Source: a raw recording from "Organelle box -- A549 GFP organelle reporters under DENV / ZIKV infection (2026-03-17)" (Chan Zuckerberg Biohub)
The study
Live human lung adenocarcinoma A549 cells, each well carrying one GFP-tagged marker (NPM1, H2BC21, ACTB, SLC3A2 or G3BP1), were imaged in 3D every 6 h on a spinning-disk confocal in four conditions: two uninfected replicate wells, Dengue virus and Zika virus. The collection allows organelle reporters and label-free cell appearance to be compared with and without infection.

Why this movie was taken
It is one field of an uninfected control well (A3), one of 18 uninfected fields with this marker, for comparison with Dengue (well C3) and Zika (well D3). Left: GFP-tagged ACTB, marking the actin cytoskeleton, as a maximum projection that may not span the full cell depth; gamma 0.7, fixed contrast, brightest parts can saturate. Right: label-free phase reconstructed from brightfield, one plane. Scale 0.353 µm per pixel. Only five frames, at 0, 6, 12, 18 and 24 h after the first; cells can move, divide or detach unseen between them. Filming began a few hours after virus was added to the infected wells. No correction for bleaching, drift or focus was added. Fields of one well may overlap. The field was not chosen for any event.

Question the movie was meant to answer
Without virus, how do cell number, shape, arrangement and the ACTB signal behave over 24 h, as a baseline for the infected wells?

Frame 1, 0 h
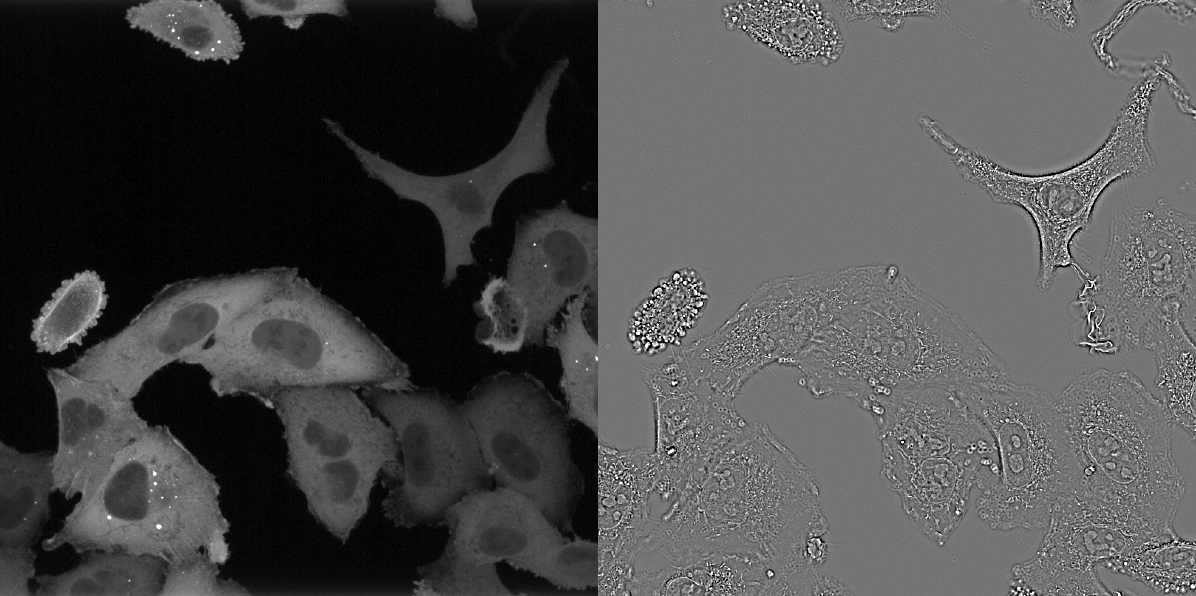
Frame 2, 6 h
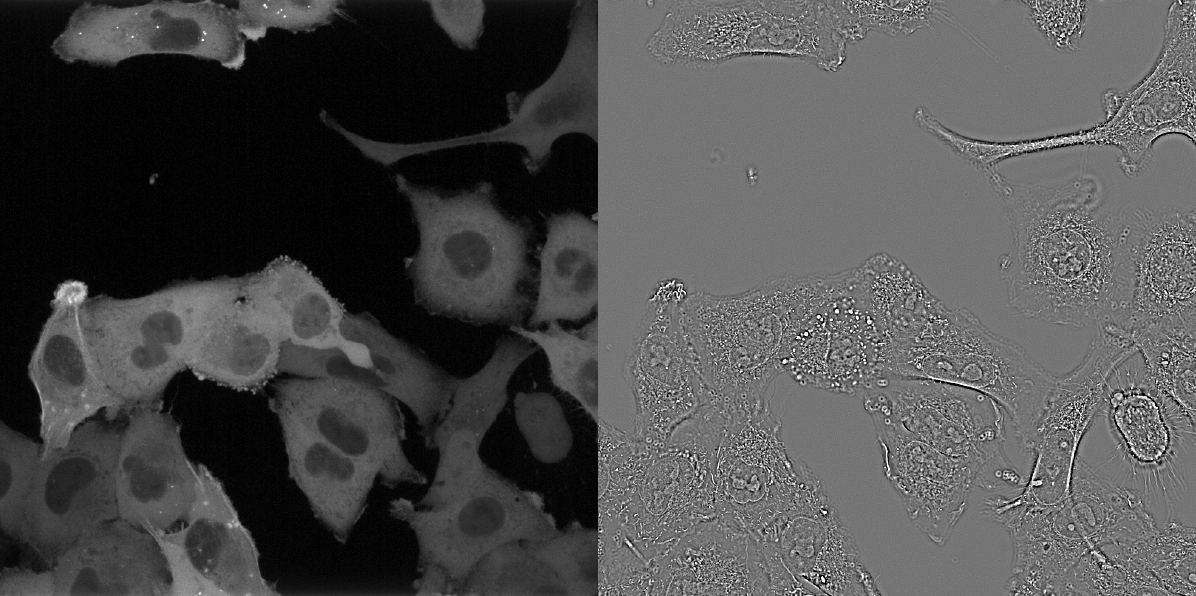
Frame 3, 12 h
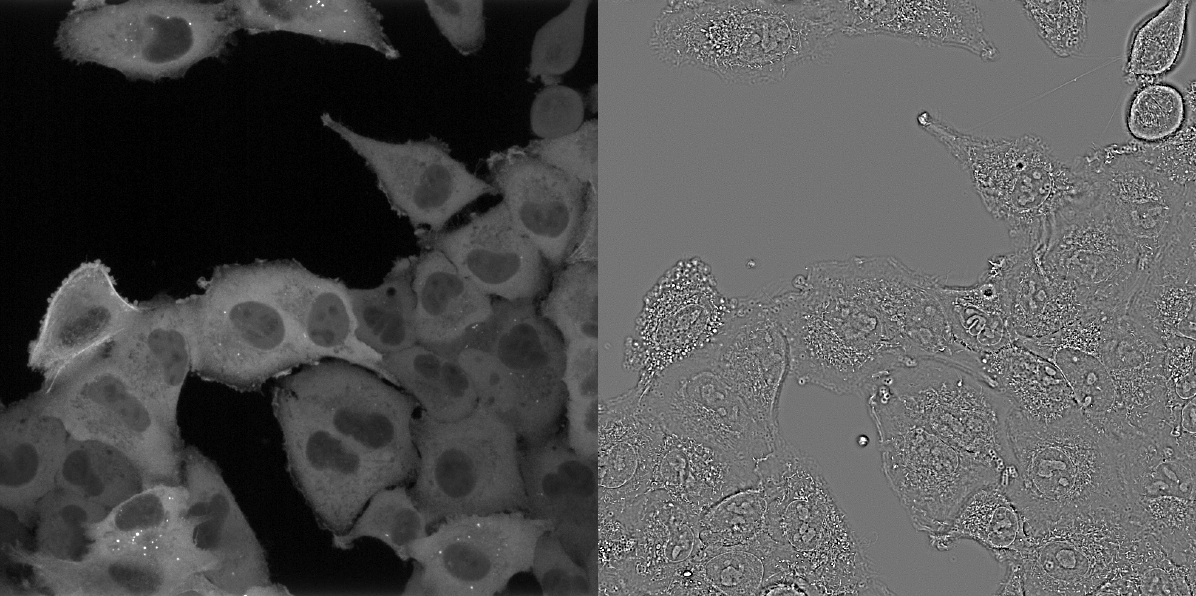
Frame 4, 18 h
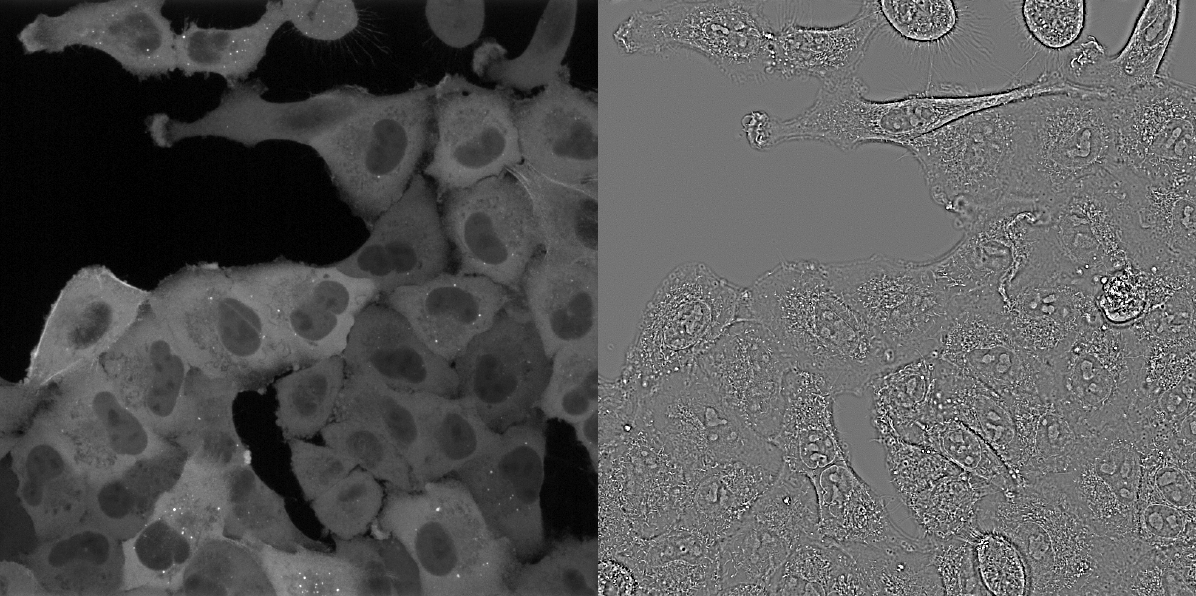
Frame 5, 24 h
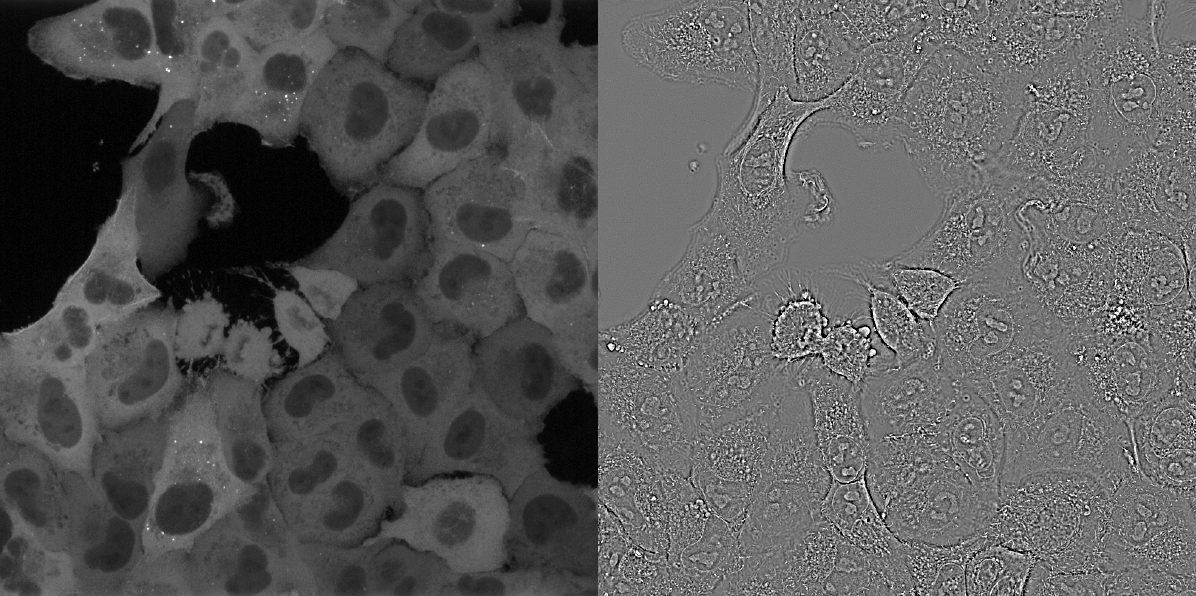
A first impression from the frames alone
Two nuclei, then four small cells, then four lobed nuclei within one smooth outline. A clearly two-nucleus cell persists from 0 to 12 h. Four small cells with faint nuclei fill its outline at 18 h, and four larger, lobed nuclei share a smooth outer contour at 24 h. Possible explanations are division into more than two, failed separation or re-fusion, or close packing of respread cells. The retained collective outline is seen; the lineage is inferred. A binucleate cell returning to proliferation would matter for a baseline that counts nuclei as cells.

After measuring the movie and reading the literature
Two-nucleus patch divides: one cell or two?
What looks like one cell with two nuclei becomes four cells and then a smooth four-nucleus patch, but the images cannot say whether it began as one cell or as two tightly joined cells that each divided normally, because this marker can hide the border between touching cells.

First, the limit: the deciding question, whether the patch at 0-12 h is one cytoplasm or two, cannot be tested here. There is no membrane marker, no bleaching experiment and no frame between 12 and 18 h.

What is seen is as the first reader described, in one patch. Two nuclei lie in one outline from 0 to 12 h. At 18 h four small cells with faint nuclei occupy that spot, separated by open gaps and lines. At 24 h four larger nuclei (149-173 µm²) lie inside one smooth contour, with short lines left between some of them in phase.

The inference that it began as a binucleate cell is weaker. The label is mostly cytosolic and shown as a maximum projection, so contacts between equally bright cells can disappear. I followed four seamless outlines with several nuclei in uninfected2_7. One, a bright pair with no GFP dip between its nuclei for 12 h, is still joined by a neck at 18 h but at 24 h shows a single-nucleus cell bordered from the cell above. A second probably resolves, with unequal GFP in its two parts. Two stay seamless to the end. In uninfected2_6 two bright cells, distinguishable from the start, become four and end as four nuclei in a near-continuous patch. So a smooth patch with four nuclei does not require fusion, and a seamless pair does not always mean one cell.

I therefore slightly favour two apposed cells, probably sisters, each dividing once (about 52 %). Daughter nuclei are near-equal and parent nuclei are the size of single nuclei nearby. A true binucleate cell dividing into four remains a serious rival (about 33 %). No internal border or sharp GFP step was found at 0-12 h, outer borders are visible, both nuclei divided in the same interval, and cells with several nuclei do appear in this line. My search for a hidden border in phase failed its positive controls and is set aside. Re-fusion is unlikely given the 18 h gaps. The lobed shape of the 24 h nuclei is common in all four uninfected fields.

The record is silent on this. Mistaking neighbours for a binucleate cell is known (PMC11755469), and so are division and multipolar division of binucleate cancer cells (PMC3208627, PMC6721694, PMC5355243). Nothing beyond a possible untreated A549 example would be new. The practical point: pairs of nuclei without a visible border in this marker should be scored as unresolved, not as binucleate. A membrane and histone marker at ten-minute intervals would settle it.

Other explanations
1. A true binucleate cell divides multipolarly into four cells, which then pack closely: about 33 %. For: no internal border or GFP step for 12 h, near-synchrony, and multinucleate cells do seem to occur in this line (three-nucleus outline in uninfected2_7 at 18-24 h; large one in ZIKV_1). Against: four near-equal nuclei are not specially expected from a tetrapolar division (established knowledge), and the marker is known to miss borders in at least one case here. Not excluded.
2. Incomplete separation or re-fusion into a tetranucleate cell by 24 h, from either start: about 7 %. For: smooth contour, similar GFP. Against: open gaps at 18 h between A/C and B/D, remaining phase lines at 24 h, and similar GFP is expected among kin.
3. Neighbours moved into the place of a departed cell: about 8 %. Against: same footprint, similar GFP, all four nuclei newly formed-looking. Cannot be excluded at 6 h spacing.

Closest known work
Nearest: PMC11755469 (opened at passages): two neighbouring mononucleate adherent cells mistaken for a binucleate one. Same pitfall; there fixed lens cells with DAPI alone, resolved by a cytoplasm stain; here a live cytoplasmic marker that itself may miss the border.
PMC3208627 (opened at passages): 86-91 % of induced binucleate HCT116, H1299 and HeLa cells entered mitosis; a tetrapolar spindle in cells with extra centrosomes is shown. Differs: induced binucleation, chromatin marked.
PMC6721694 (opened at passages): polyploid and binucleate cancer cells dividing multipolarly, and cell-pair fusion (0.2-0.4 % spontaneous), MGC-803 and MCF-7; it cites 97 % of binuclear HeLa forming tri- or tetrapolar spindles.
PMC5355243 (opened at passages): binucleate cells dividing bipolarly or multipolarly and daughters fusing again; asbestos-treated HBEC and MeT5A.
PMC2289843, PMC10413984: not opened.
Left as new: at most an untreated A549 example, and its lineage is unproven.

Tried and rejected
Results against or not supporting my preferred reading:
- GFP step across the presumed midline at 0, 6 and 12 h: no sharp step, only gradual or patchy change. Ring GFP around the two nuclei differs modestly (219/212, 194/219, 181/215), which thickness could explain.
- Oriented line filter with least-cost path for a hidden border in phase: percentile against random paths 96 (0 h), 78 (6 h), 86 (12 h); 24 h lines 90, 94, 52; the clear 18 h central line 98. The comparison pairs scored only 28-73, so the test fails its positive controls and counts for neither side.
- Absence of a GFP dip between nuclei: also absent in the bright pair that later shows a border, so it does not prove shared cytoplasm.
- My first draft said the bright pair was separated at 18 h. Closer inspection shows a neck still joining it then; the claim is narrowed to 24 h. The 12 h bright line in the grey pair could be cytoplasm squeezed between nuclei.
- 2 of 4 seamless outlines in uninfected2_7 stayed seamless to 24 h.
- Nuclear areas cannot separate one tetrapolar from two bipolar divisions.
- Lobed nuclei as a special sign: rejected, 33-76 % of segmented nuclei have solidity below 0.93 in four uninfected fields.
- Registration for drift unusable. A check printed nothing; a check stopped with an error after seven cases, finished in a check.

